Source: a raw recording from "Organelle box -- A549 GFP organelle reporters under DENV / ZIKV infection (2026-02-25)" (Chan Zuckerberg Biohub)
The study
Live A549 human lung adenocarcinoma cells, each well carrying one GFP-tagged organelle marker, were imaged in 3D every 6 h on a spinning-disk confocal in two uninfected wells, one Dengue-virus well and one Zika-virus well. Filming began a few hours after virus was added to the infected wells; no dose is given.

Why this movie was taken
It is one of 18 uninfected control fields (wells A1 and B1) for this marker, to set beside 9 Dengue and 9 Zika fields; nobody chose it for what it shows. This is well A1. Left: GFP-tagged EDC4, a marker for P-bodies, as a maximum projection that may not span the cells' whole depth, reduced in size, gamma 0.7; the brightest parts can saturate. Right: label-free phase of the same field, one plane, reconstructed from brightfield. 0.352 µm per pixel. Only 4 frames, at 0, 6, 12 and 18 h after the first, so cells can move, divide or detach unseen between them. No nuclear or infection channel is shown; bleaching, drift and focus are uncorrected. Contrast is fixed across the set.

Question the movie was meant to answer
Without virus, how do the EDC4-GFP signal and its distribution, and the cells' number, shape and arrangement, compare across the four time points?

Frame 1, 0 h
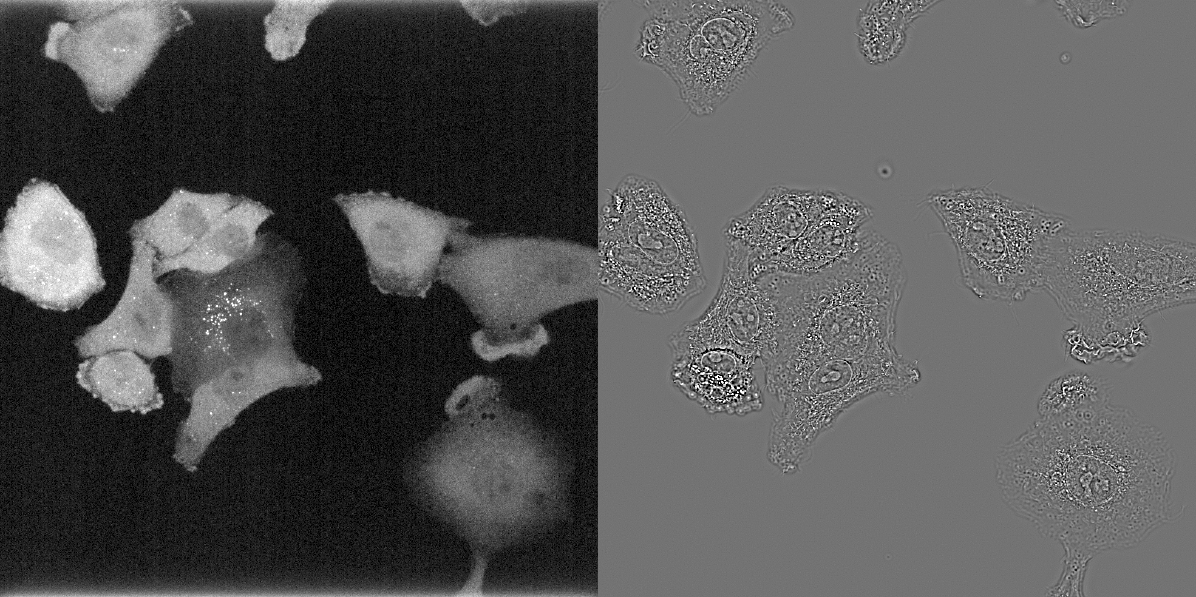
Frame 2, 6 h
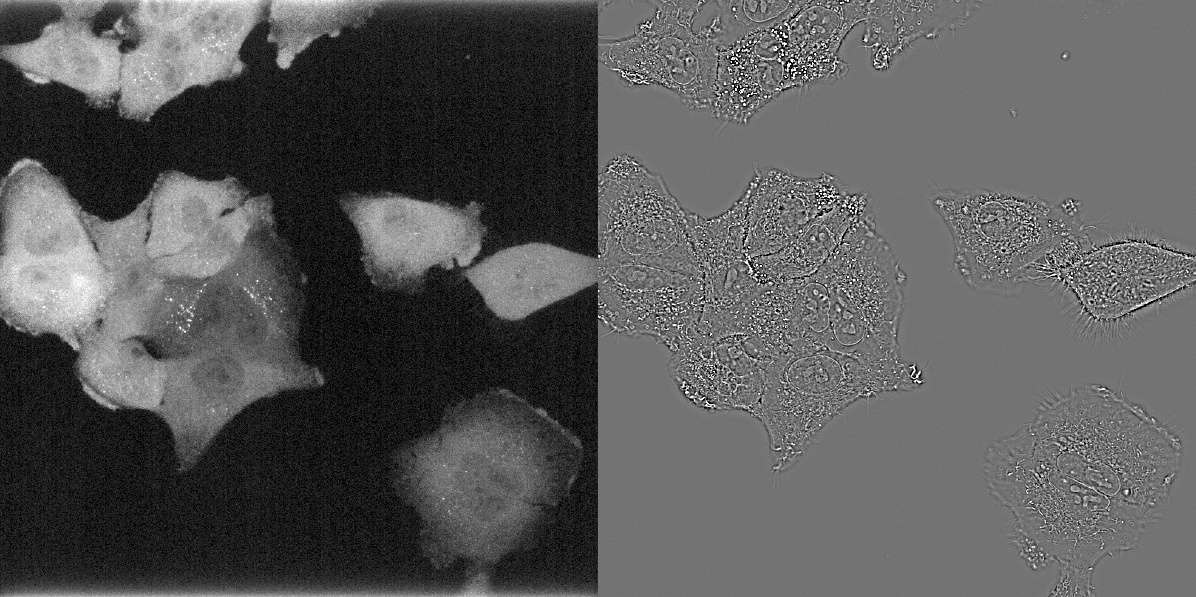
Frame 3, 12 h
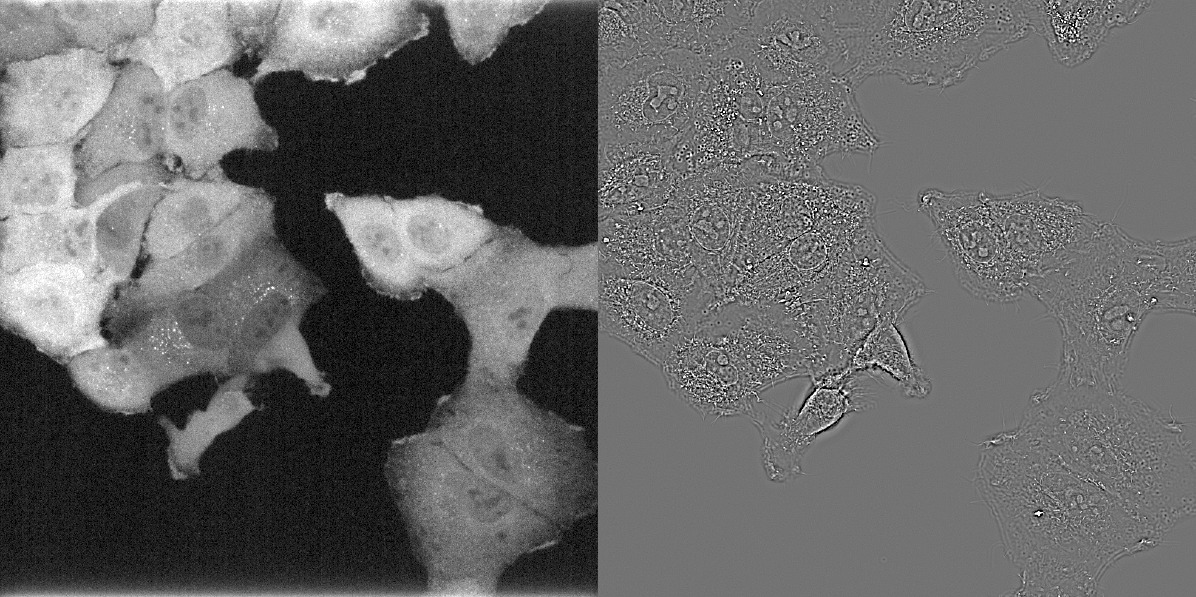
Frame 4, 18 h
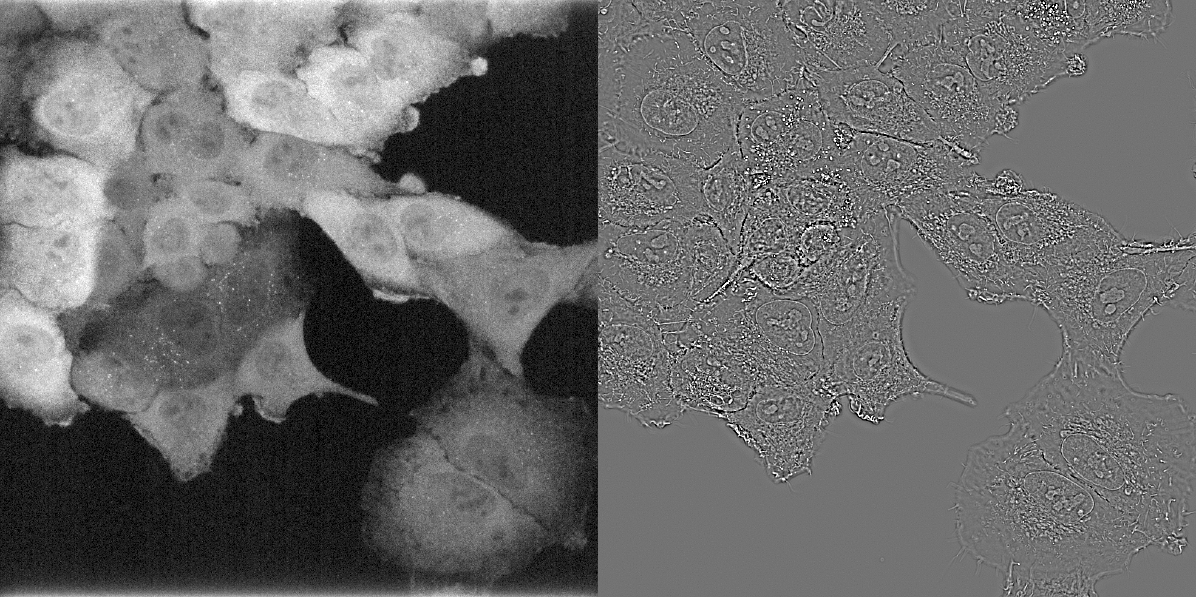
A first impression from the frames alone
Punctate group becomes two groups on the outward sides of two nuclei. At 0 h one dense group of EDC4-GFP puncta sits beside a single nucleus. At 6 and 12 h there are two groups, one on the far side of each nucleus, with little between the nuclei. This polar, roughly mirror-image layout is what pericentrosomal lysosomes or Golgi-associated bodies would show after being shared at division. In U2OS cells, P-bodies dissolve at mitosis and reform without memory of the mother's number, so dozens of puncta in both halves would be unexpected for ordinary P-bodies. The movie cannot tell inherited autofluorescent granules from condensates that reform near the centrosome. Division itself was not caught.

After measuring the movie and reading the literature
One cluster of dots becomes two, unequal groups
In one uninfected lung cancer cell, a cluster of EDC4-GFP dots beside a single nucleus had become two unequal groups beside two nuclei six hours later; an unseen cell division probably explains this, but only one of the two groups consistently faces outward and what the dots are was not tested.

Three things the claim needs could not be tested: the division was not filmed, nothing marks the centrosome or lysosomes, and there is no untagged control. One test went against it: only one of the two dot groups consistently faces outward.

What is seen, in one cell: a large, dim A549 cell has a crescent of EDC4-GFP dots beside a single nucleus. Six hours later the same dim territory holds two narrow nuclei pressed together, with dots beside each. The dots are real: 32-56 maxima per frame against 0-3 equally deep minima. Saturation, drift and repeated frames do not explain them.

The left group has 88-94% of its dots in the outward half at 6, 12 and 18 h, where chance gives 61-70%. The right group has 36-46%, below chance, and has no single direction by 18 h. Along the horizontal, 6 h looks mirror-like (20, 3 and 11 dots), but along the line joining the nuclei eight lie between them, and by 12 h ten do on the horizontal. The touching nuclei leave little room between them at 6 h. Shares are unequal, about 25 to 15. The maximum projection hides depth and can overlay neighbours, but would not create two separated groups.

Division is the likeliest cause (inference). Dots lie in more granular cytoplasm in all four frames, but that comparison is biased by the sister nucleus, and single dots do not match phase grains.

Whether dots were inherited is open. The nearest paper, PMC3534667, shows U2OS P-bodies dissolving before mitosis and re-forming at cytokinesis, with no memory of number. Of four mitotic-looking cells here, all in infected wells, three have 0-2 dots and one, a flat metaphase cell in a Dengue well, keeps nine, though only four pass the stricter limit. Two of the negatives are round cells the projection may not span, and the elongated one is not certainly mitotic. Dot light fell 39% over the unseen division, but dot density falls over time in four of four uninfected movies.

None of five other movies showed a second symmetric pair. The one other candidate division, in the same well, was unequal. P-bodies at the centrosome of early-G1 daughters are known, two per cell (PMC3179929).

Verdict: one probable division, with dots beside both nuclei and polarity on one side only; ordinary in kind. The dotted metaphase cell is a single-cell lead. Untagged cells, DCP1A and LAMP1 staining and filming every few minutes would decide it.

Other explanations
What the dots are (mutually exclusive):
1. P-bodies that dissolve at mitosis and re-form, about 50%. For: 3 of 4 mitotic-looking cells nearly dot-free; published dissolution and rapid re-formation. Against: about 40 dots against 7±3 in U2OS S/G2, although up to about 50 per astrocyte is reported; 1 of 4 mitotic cells keeps dots. The 3 negatives are weak: two are bright and round and may exceed the projection, and the elongated one is not certainly mitotic.
2. Autofluorescent or lysosome-like granules shared at division, about 25%. For: 1 of 4 mitotic cells with dots; granular zone. Against: no dot-by-dot match to phase grains.
3. Mixed, or EDC4 bodies that resist dissolution, about 25%. For: both kinds of mitotic cell exist. Not tested.

Where the second nucleus came from:
4. Migration, or overlapping nuclei already at 0 h, about 15%. For: a maximum projection can superpose nuclei; 18 h sizes differ. Against: single outline and same dim level.

The bilateral look at 6 h:
5. Geometry. Abutting nuclei leave little cytoplasm between them, so few dots can lie there. Not excluded; the right group is below chance for outwardness.
6. Noise, saturation, drift or repeated frames: rejected for the dots.
Projection and excerpting: the projection could superpose dots lying above or below a nucleus, or belonging to an overlapping neighbour, and hides depth, so polarity is known in two dimensions only. It would not by itself create dots or two separated groups. Six-hour sampling and picking this cell for its look favour an apparent pattern.

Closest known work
NEAREST: PMC3534667 (opened, passages): live GFP-Dcp1a in U2OS; P-bodies disassemble before mitosis and re-form during cytokinesis; numbers not remembered, daughters have fewer (example 2 before, 4 and 7 after; mean 7±3 in S/G2). Same: fewer dots after division, unequal daughters. Differs: dozens of dots, A549, EDC4, 6 h sampling, division unseen.
PMC3179929 (opened, passages): two GW/P bodies at the centrosome in astrocytes, including early-G1 daughters; cites the same for U2OS; up to about 50 bodies per astrocyte. Same: bodies near the centrosome in both daughters and high counts. Differs: two bodies, not a cluster; no centrosome marker here.
PMC4356155 (opened, passages): GW bodies absent in G1, more and larger in late S/G2. Same: cell-cycle change. Differs: no position.
PMC4053424 (not opened, listing): one-way mother-to-daughter P-body transport in yeast.
PMC10941482 (not opened, listing): Golgi unlinking before mitosis; background.
LEFT AS NEW: only a one-cell example of many dots beside both nuclei, and one dotted metaphase cell in a Dengue well.

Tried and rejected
Went against the first reader: outward placement of the right group (below chance); emptiness between the nuclei at 12 h (10 dots); a second symmetric pair (the one candidate was unequal). Went against my reading: dots on individual phase grains (no match); uniform loss of dots at mitosis (1 of 4 keeps them); a fixed inherited number (light falls 39%).
Methods: the local-noise detector undercounts dense clusters, so background-binned noise and absolute thresholds were added. A check returned nothing, as did a check, so the work was redone in a check. A check listed 11 maxima in a wider metaphase box; two at its right border (x=364) may belong to the neighbour, leaving 9. Dot-rich uninfected2_2 gave a one-nucleus cluster, not a pair. Searches in checks missed the key paper, found in a check.

